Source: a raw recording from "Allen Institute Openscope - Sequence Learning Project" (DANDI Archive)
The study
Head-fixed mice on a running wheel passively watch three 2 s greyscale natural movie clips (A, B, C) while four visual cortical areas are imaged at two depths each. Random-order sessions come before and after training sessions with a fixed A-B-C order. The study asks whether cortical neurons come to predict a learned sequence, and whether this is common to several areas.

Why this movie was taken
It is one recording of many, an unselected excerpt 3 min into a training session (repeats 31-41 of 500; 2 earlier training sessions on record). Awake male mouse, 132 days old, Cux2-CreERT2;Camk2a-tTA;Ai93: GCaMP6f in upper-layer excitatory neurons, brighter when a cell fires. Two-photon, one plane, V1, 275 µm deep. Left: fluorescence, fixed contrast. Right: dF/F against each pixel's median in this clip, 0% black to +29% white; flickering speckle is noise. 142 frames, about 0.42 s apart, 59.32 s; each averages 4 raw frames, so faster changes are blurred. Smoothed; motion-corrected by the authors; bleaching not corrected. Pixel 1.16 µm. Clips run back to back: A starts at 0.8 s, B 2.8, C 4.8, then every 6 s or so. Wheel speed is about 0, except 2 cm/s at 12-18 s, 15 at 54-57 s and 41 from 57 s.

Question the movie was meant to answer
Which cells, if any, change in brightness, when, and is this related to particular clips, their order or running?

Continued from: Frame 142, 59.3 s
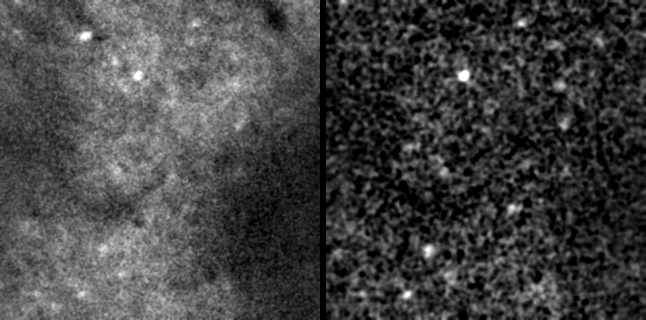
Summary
Upper-layer excitatory neurons in V1 combine thalamocortical visual drive with local and feedback input. When they spike, calcium enters and GCaMP6f brightens, then fades as calcium is cleared. Here the neurons mostly fired sparsely, in short bursts that usually lasted one to three frames. Many of the strongest sites measure about 11-14 µm, large enough to be somata, though smaller ones may be processes.

Early activity was isolated (0.8-14.7 s), with the strongest burst in C at 5.5 s. Several cells then fired together in B (15.6 s), and at least ten sites were active in C (18.1 s), mostly fading by 18.5 s. Smaller, changing groups followed, with lulls near several clip changes (21.0, 22.7, 50.9, 53.0 s). A strong joint burst came in B at 51.7 s in a still mouse. Recruitment rose again from 56.8 s and stayed raised through fast running; one cell fired on from B into C (58.1-59.3 s). The haze often rose mid-clip and fell near clip ends.

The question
The movie answers this partly. It clearly shows which sites brighten and when: at least ten at 18.1 s, at least five at 51.7 s, and few at 22.7 s. Most sites do not repeat with the clips, but a few do. A patch just below the constantly bright body lit 0.7-1.5 s into C in five of nine C clips (5.5, 18.1, 24.0, 48.0 and 53.9 s) and never in A or B. An upper-edge site lit 1.5-1.8 s into A in five of ten (20.6, 26.5, 32.4, 44.6, 50.5 s) and once early in C. A side-edge site lit late in A at 32.4, 38.7 and 44.6 s, running on into B twice. Five of 158 sites were locked to the cycle at a level where chance predicts fewer than one.

Running is not required (51.7 s), and 55.5 s was almost quiet during it. Yet about 6-7 sites per frame were active at 57-59.3 s, against 1-2 at 24-54 s, so modulation is plausible; one bout cannot prove it. Order effects are not answered, because the order never changed. Late-A firing could look like anticipation of B, but in a random-order session five days later the place of the side-edge site lit late in six of nine A clips, before A, B, C or grey. That favours A's content. Traces across many repeats and random-order sessions are needed.

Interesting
1. The haze fell late in many clips, at rest and while running (16.4, 20.6, 28.6, 58.5 s). The GCaMP-poor dim region shares much of each swing, and in the random-order session it followed each clip's identity and varied about half as much under grey. Stray screen light is therefore the likely main cause. Surges at 15.6, 20.2, 51.7 and 56.0-59.3 s exceed it in the brighter tissue and are probably partly neuropil; focus shift remains possible. Shield the screen, or image tissue lacking GCaMP.

2. B recruited largely different cells on different passes (15.6, 33.2, 51.7 s), although one central site returned at 15.6-16.4, 40.0 and 51.7 s. Internal state, adaptation or variable inputs could gate the same stimulus. I am fairly sure of the variability, unsure of the cause. Relate single-cell responses to pupil size, face movement and eye position over all 500 repeats, after excluding focus shifts.

3. Neighbouring sites burst in succession within B (21.5-21.9 and 57.6-58.1 s), but these are two different pairs. They may prefer successive image features, or local connections may pass activity on. That they are separate structures is fairly secure; no sequence repeated. Use faster imaging, shuffled movie frames and targeted photostimulation of the first cell.

